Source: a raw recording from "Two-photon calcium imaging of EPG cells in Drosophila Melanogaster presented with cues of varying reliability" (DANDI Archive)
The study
The authors image EPG neurons, the head-direction (compass) cells of the Drosophila central complex, and ask how cue reliability shapes the head-direction signal and how cues are combined and learned. Cues are a bright stripe on a 360-degree LED panorama and/or wind.

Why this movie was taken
It is one of many recordings, not chosen for its content. A head-fixed adult female (fly 64, 60D05/GCaMP7f) walks on a ball while a bright stripe rotates in open loop, regardless of her turns; its speed, direction and position are not in the file. The protocerebral bridge runs across the frame; each half maps the full circle of directions. GCaMP7f brightens with calcium. Top: fluorescence. Bottom: rise above each pixel's 20th percentile, where leftover brain movement also shows. 138 frames, 0 to 29.88 s (about 0.22 s each); each averages two volumes and all 12 planes, so depth is lost. Rotated, possibly mirrored, motion-corrected, smoothed; no scale. Cumulative heading (degrees): 0 at 0 s, 22 at 1 s, 15 to 16 from 3 to 10 s, -14 at 11 s, 8 at 14 s, -27 at 17 s, -93 at 20 s, -249 at 23 s, -299 at 27 s.

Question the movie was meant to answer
How does EPG activity in the bridge behave over time while a stripe rotates independently of the fly's turns?

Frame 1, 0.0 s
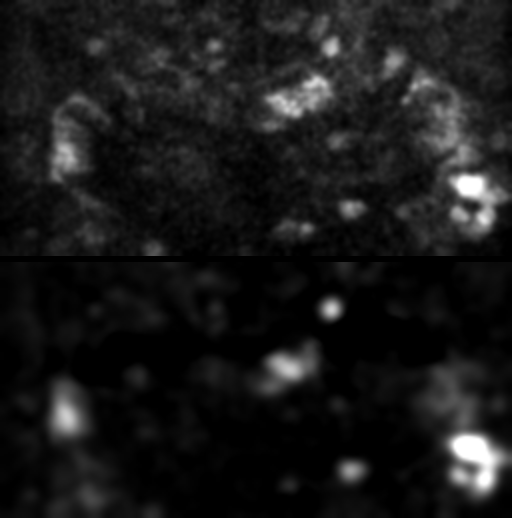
The system is the fly's compass. EPG neurons receive input in the ring-shaped ellipsoid body and send axons to the glomeruli of the protocerebral bridge. In other studies, recurrent excitation, together with broad inhibition, holds a single bump of activity on the ring. Because each half of the bridge maps the full circle, that bump appears here twice. PEN neurons shift it when the fly turns (PMC5440168), while inhibitory ring neurons carry visual cues whose synapses onto EPGs are plastic (PMC9477501). Normally these inputs agree. Here the stripe moves regardless of her turns, so the bump could follow the stripe, follow her turning, or compromise between them.

At the start, calcium is concentrated in the outer glomeruli of one half and in a patch next to the midline, apparently among the innermost glomeruli of the other half. Both rise above their own baselines while much of the bridge between them stays dark. Outer and opposite inner glomeruli encode similar directions, so this fits one compass bump seen in duplicate. The other outer arm is only weakly active. The very bright, compact cluster beside it and the isolated round spots are probably EPG cell bodies rather than bridge glomeruli, and one frame cannot separate their activity from a focal plane still settling as recording begins. Nor can it tell which cue set the bump's position.

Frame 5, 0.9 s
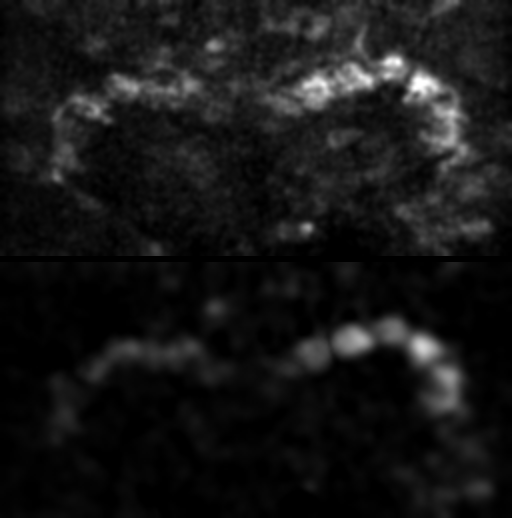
The compass signal leaves its starting direction quickly, apparently by two routes at once. In the half that began active beside the midline, peak calcium steps outward from the innermost glomeruli to the middle ones by 0.7 s. Meanwhile the shoulder and outer arm of that half brighten, and by 0.9 s the shoulder is the strongest site. In the other half, activity fades in the outer arm and appears, more weakly, across the middle glomeruli. The two halves therefore still change together, as copies of one EPG signal should.

The neighbour-to-neighbour steps suggest a bump rotating outward through the stronger half. But the innermost and outer-arm glomeruli are near neighbours in direction, so the arm's rise could equally be the bump wrapping round the opposite way. The direction of this first shift is therefore unsettled.

With roughly 45 degrees per glomerulus, moving about two or more exceeds her 22-degree turn, so turning alone probably does not explain it. The rotating stripe may be pulling the bump through ring-neuron inhibition, but its position is unknown. Slow GCaMP decay may blur old and new directions, but cannot explain glomeruli that brighten.

The bright cluster and round spots are gone by the second frame while the bridge signal continues. The same happens at the start of this fly's other recording, so settling focus explains them better than cell-body activity.

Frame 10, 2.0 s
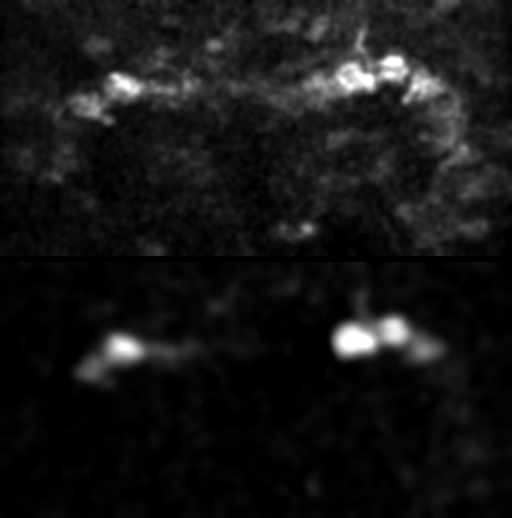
The compass settles from a broad, divided signal into two compact copies of one bump. In the stronger half, the lingering activity in the inner glomeruli fades first. Calcium then peaks on the shoulder near the outer arm before passing inward by one or two glomeruli, as the arm goes dark. In the other half, activity beside the midline fades while glomeruli farther out brighten. Both copies therefore move the same way along the bridge, as expected when one EPG bump rotates on the ring.

Because the surviving glomeruli brighten as the others fade, this is more than GCaMP decay. Recurrent excitation and broad inhibition have probably let one direction win. Whether that inhibition comes mainly from Δ7 neurons in the bridge or from ring neurons is debated (PMC10353971).

Her heading is 22 degrees at both 1 and 2 s, so turning can hardly explain the shift. The stripe could be drawing the bump, or the ring may be relaxing after the earlier broad spread; without stripe position, neither is established.

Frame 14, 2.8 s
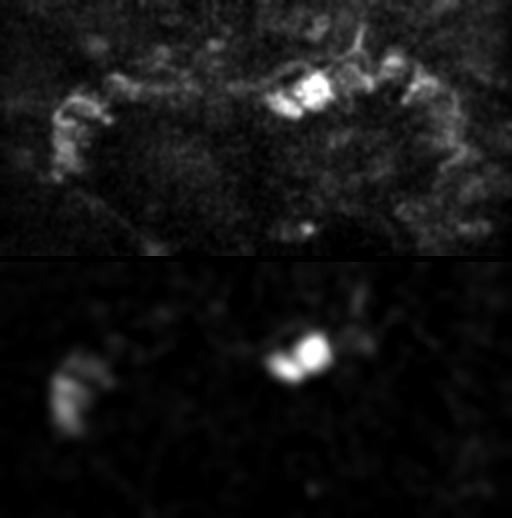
The EPG bump keeps rotating in the direction it took as it settled, one neighbouring glomerulus at a time rather than by a jump. In the stronger half, the next glomerulus inward begins to rise at 2.2 s while the old peak is still bright. By 2.4 s it has become the peak, and the old glomeruli then fade as the one nearer the midline strengthens. In the other half, activity passes outward along the shoulder into the arm, so both copies again move the same way.

The handoff is what a moving attractor bump should produce: active EPGs recruit their neighbours, and inhibition silences those left behind. Read from both halves, the bump has moved about two glomeruli, roughly 80 to 100 degrees, in 0.9 s, mostly by 2.4 s. Her heading changed by only about 6 degrees, so her turning is an unlikely driver.

The bump is now near its 0 s position, and her heading is only about 15 degrees from its start. A return after a transient excursion therefore remains as plausible as pursuit of the stripe.

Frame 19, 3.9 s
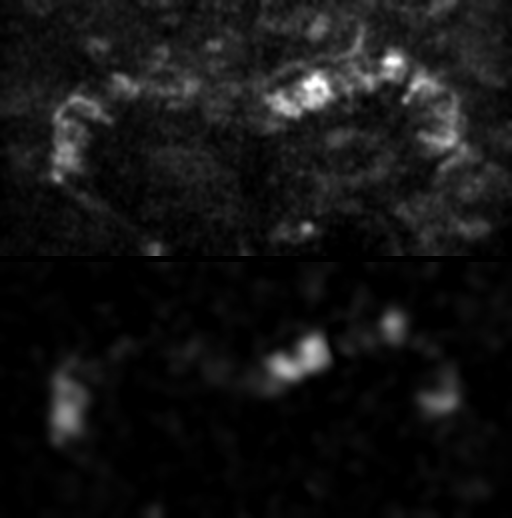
The EPG bump first drifts slightly further the same way, then weakens as activity appears elsewhere on the ring. In the stronger half, the second glomerulus from the midline dims from 3.1 s, leaving the innermost as the peak by about 3.5 s. In the other half, calcium moves from the shoulder down the outer arm. Her recorded heading is nearly flat, so self-turning probably does not drive this; stripe input remains possible.

By 3.9 s both original peaks have dimmed, while the stronger half's outer arm and a shoulder glomerulus have brightened over two to three frames. Because each half maps a full circle, innermost and outer-arm glomeruli are near neighbours in direction, so the arm signal could be the bump wrapping round. Wrapping does not explain the shoulder spot, and the matching rise beside the midline in the other half is faint at best.

More probably, inhibition is briefly failing to keep one direction dominant, perhaps because the stripe favours another. Residual brain movement could contribute.

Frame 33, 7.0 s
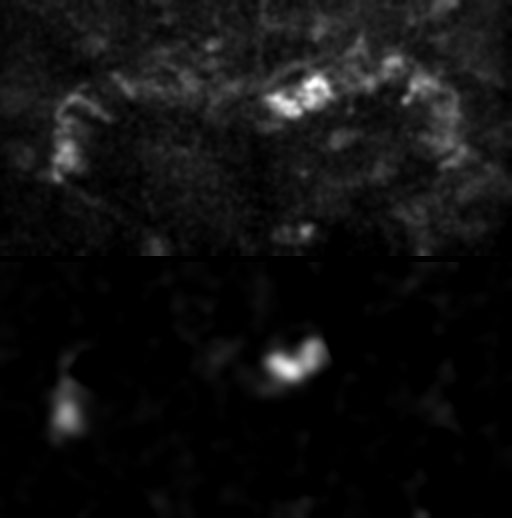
The EPG bump is dragged through a full cycle, probably a complete lap of the compass, while the fly's heading does not change. By 4.4 s activity is weak and spread over most of the bridge. By 5.0 s the stronger half is bright from shoulder to outer arm and dark beside the midline, while the other half has switched from its arm to inner and middle glomeruli. The peak then passes inward in the stronger half and outward in the other, narrowing until 7.0 s repeats the 3.5 s pattern.

Crossing the map's edge was abrupt and broad rather than a clean neighbour-to-neighbour handoff. The outer arm lights up, as a wraparound should produce, but middle glomeruli brighten at the same time, so a backward sweep is not excluded. Inhibition probably released the old direction as new input recruited several glomeruli, and competition then sharpened the bump.

The copy in the other half's outer arm is now only about half as bright as at 3.5 s. EPG activity rises with turning speed in other flies (PMC5440168), so a lack of turning may be weakening the bump. Her heading stays near 15 degrees, so turning cannot explain the movement. The rotating stripe is now the likeliest driver, though internally generated drift remains possible.

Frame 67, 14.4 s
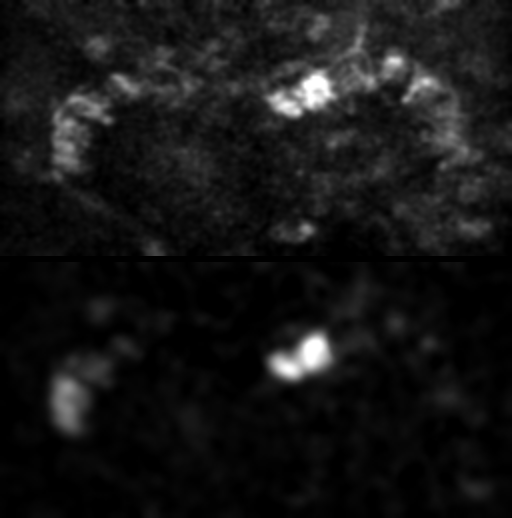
The EPG bump circles the compass repeatedly, and it strengthens once the fly begins to turn again. While her heading is flat, one lap crosses the map's edge cleanly. From about 7.4 to 8.5 s the stronger half's outer arm brightens as its innermost glomeruli fade, a neighbour-to-neighbour handoff across the wrap. This lap is dim, with shoulder glomeruli reaching only about half their 2 s brightness. A second full lap ends at 14.4 s, in the same direction and at about the same pace, roughly 3.9 s.

The second lap is stronger, after her heading swings about 30 degrees by 11 s and mostly back by 14 s. Turning or the walking that goes with it probably raises EPG activity, as in other flies (PMC5440168), without reversing the bump. Steady one-way rotation despite these turns strengthens the case that ring neurons tie it to the stripe, though proof needs stripe position.

The second lap is not uniform. Near 12.0 s the bump collapses into weak activity across most glomeruli, then re-forms from the stronger half's outer arm and, faintly, the other half's inner glomeruli. From 12.9 s calcium passes smoothly inward through the stronger half and outward in the other at about 110 to 120 degrees per second, faster than the lap average of 93. The collapse falls at the same map position as at 4.4 s, so chance failure of inhibition or brain movement is less likely. Visual drive onto EPGs may be weak for that direction, perhaps when the stripe is behind her.

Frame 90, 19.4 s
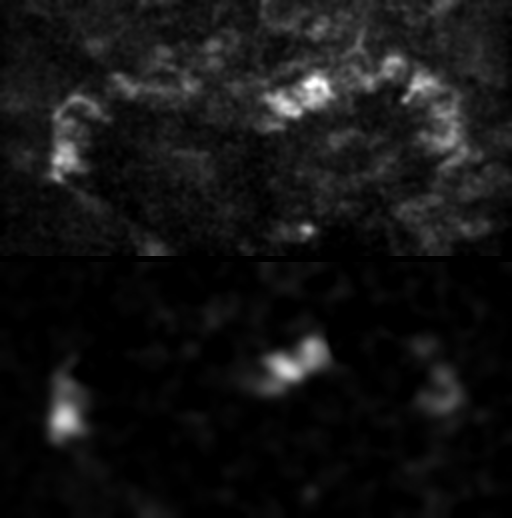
The compass keeps circling in the same direction even though the fly has begun a sustained turn. EPG activity completes a little over one cycle, with 18.3 s matching 14.4 s and 19.2 s matching 15.3 s, so a cycle takes about 3.9 s, as before. Her heading falls by roughly 25 degrees from 14 to 17 s and about 37 more by 19 s. Because the stripe's motion ignores her turns, a stripe-locked bump should hold this pace. Any PEN contribution is probably small, though a modest slowing would be hard to detect.

The map-edge weakness returns at 16.1 s, supporting weak visual drive there. The stronger half's outer arm rises from 15.3 s while its innermost glomeruli remain active, so neighbouring directions are probably being recruited across the wrap. Middle glomeruli in both halves also flicker up at 15.7 s. By 16.6 s the shoulder has ignited within two frames while the arm fades, so the bump seems to jump part of the way rather than pass through every glomerulus, and a full lap is likely but not certain.

By 17.0 s activity is strong and broad in both halves. It lingers, then passes inward in the stronger half and outward in the other. The outer arm begins to rise again, weakly, by 19.4 s.

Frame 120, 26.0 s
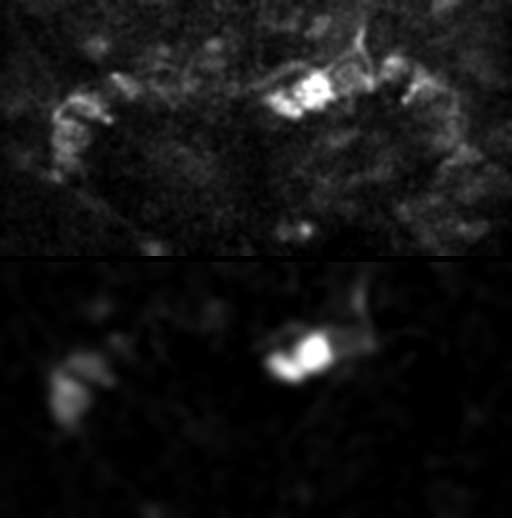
The compass keeps its roughly 4 s rhythm through the fly's fastest turning so far, but the bump now rocks back and forth instead of circling. From 19.6 s activity in the stronger half spreads back outward from the innermost glomeruli across the middle ones, reaching the shoulder by 20.5 s, while the outer arm stays dim. The other half withdraws from its arm to the middle glomeruli. Both copies then pass in their usual directions and regain the starting pattern at about 22.9 s, with a swing of about 160 degrees and no net lap.

The next cycle does the same. Several middle glomeruli brighten together at 23.3 s, the stronger half has two peaks at 24.0 s and settles on the shoulder by 24.4 s, and the bump then passes smoothly inward again. The arm stays almost dark.

Her heading falls about 156 degrees between 20 and 23 s. Full PEN-driven integration of that turn should have altered the timing substantially, so stripe input probably still sets the rhythm. The bump no longer collapses at the edge as it did at 12.0 s. Perhaps stronger recurrent drive during turning holds it in the favoured part of the map, so the stripe pulls it to and fro without carrying it across. Competition between two directions is also possible.

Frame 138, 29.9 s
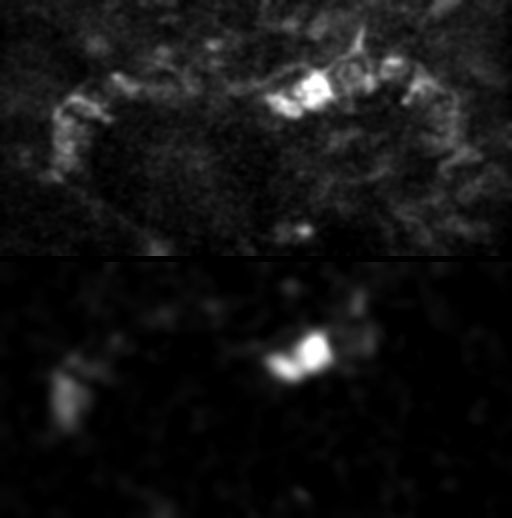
The EPG bump completes another cycle of about 3.9 s, with 29.9 s closely matching 26.0 s, and again gets there by moving back and forth along the map rather than by a clean lap. It reaches the stronger half's innermost bright glomerulus and the other half's lower arm at 26.6 s. Both copies then retreat: the second glomerulus regains the peak by 27.3 s and the third brightens by 27.5 s, while activity in the other half weakens and shifts toward its shoulder. The outer arm of the stronger half rises only faintly. By 28.6 s the bump is strong and broad across middle glomeruli, then resumes its usual direction.

Neighbouring EPGs are probably recruited backward as edge drive weakens, until stripe input recaptures the bump. A reversing stripe could produce the same pattern, but is less likely because the earlier one-way laps had the same period. The steady rhythm still favours visual control. Her heading hardly changed between 24 and 26 s, swung by about 57 degrees from 26 to 27 s, and is unrecorded after that, yet the cycle length did not visibly follow it.

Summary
EPG neurons form a ring attractor. Recurrent excitation and broad inhibition, known from other work, keep one bump of activity, copied into each half of the bridge. PEN neurons shift it with turning, and ring neurons anchor it to visual cues.

Here the bump cycled throughout. A middle glomerulus of the stronger half fell from its main peak at 2.5, 6.3, 10.1, 14.2, 18.0, 21.9, 25.8 and 29.7 s, on average every 3.9 s. In each cycle activity passed inward in that half and outward in the other. The rhythm held while her heading was flat (3 to 10 s) and during her 156-degree turn (20 to 23 s).

The way back past the map edge changed. Between about 7 and 15 s the bump made two clear one-way laps, recruiting the outer arm; the cycles before and after are probably laps too. From about 19 s it rocked over roughly 150 degrees with no net lap, and the arm stayed dim. The bump was weakest near 8 to 10 s, after several seconds without turning, and recovered after turning resumed.

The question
The movie answers it partly. EPG activity cycles steadily, with both copies moving together, largely independent of her turning. From 3 to 10 s it cycles with her heading flat, so turning cannot drive it. From 20 to 23 s she turns at about 52 degrees per second; fully integrated, that would change a 3.9 s lap to roughly 2.5 or 8.8 s, yet cycles stay 3.8 to 4.1 s long.

Other open-loop recordings make an internal rhythm unlikely. The same fly cycles every 1.94 s in another recording, half this period, and two other flies show periods of 3.7 to 3.9 s, one of them only intermittently. The stimulus therefore probably sets the rhythm, at about 93 degrees per second here. In published imaging of the same cells, the bump rotates with a rotating cue but often tracks it inaccurately, probably because the cue conflicts with self-motion signals (PMC9729112). Without stripe position the movie cannot prove locking or measure lag or offset, and the late rocking shows that matching the rhythm is not the same as tracking the stripe all the way round.

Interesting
1. The bump is weaker but circles through the outer arm when her heading is flat, and is stronger but rocks without the arm when she turns. The same switch appears in her other recording and reverses when turning stops. EPG activity is known to rise with turning speed (PMC5440168). Strong recurrent drive may hold the bump in one part of the map, or turning may change how ring neurons drive it. I am fairly confident of the pattern, not the cause; forward walking is not recorded. Comparing laps in standing and turning flies with stripe position known would test it.

2. The bump often weakens or broadens at one part of the map, and middle glomeruli in both halves usually show a weaker rise 1.2 to 1.7 s before their main peak, nearly absent near 8.3 s and strong near 23.6 s. Visual drive may be weak when the stripe is behind her, two directions may compete, or wrap-around coupling may be uneven: the ring's edge is bridged by a separate cell type, EPGt, with sparse ring-neuron input (PMC9477501). Shifting the bump-to-stripe offset would show whether the weakness follows stripe or glomerulus.

3. A thin process above the shoulder brightens about 0.4 to 0.7 s after the middle glomeruli below it. It may be an EPG neurite carrying slower calcium toward cell bodies. I am moderately sure of the delay but not the identity, since depth is lost; single-cell labelling and faster plane-by-plane imaging would test it.

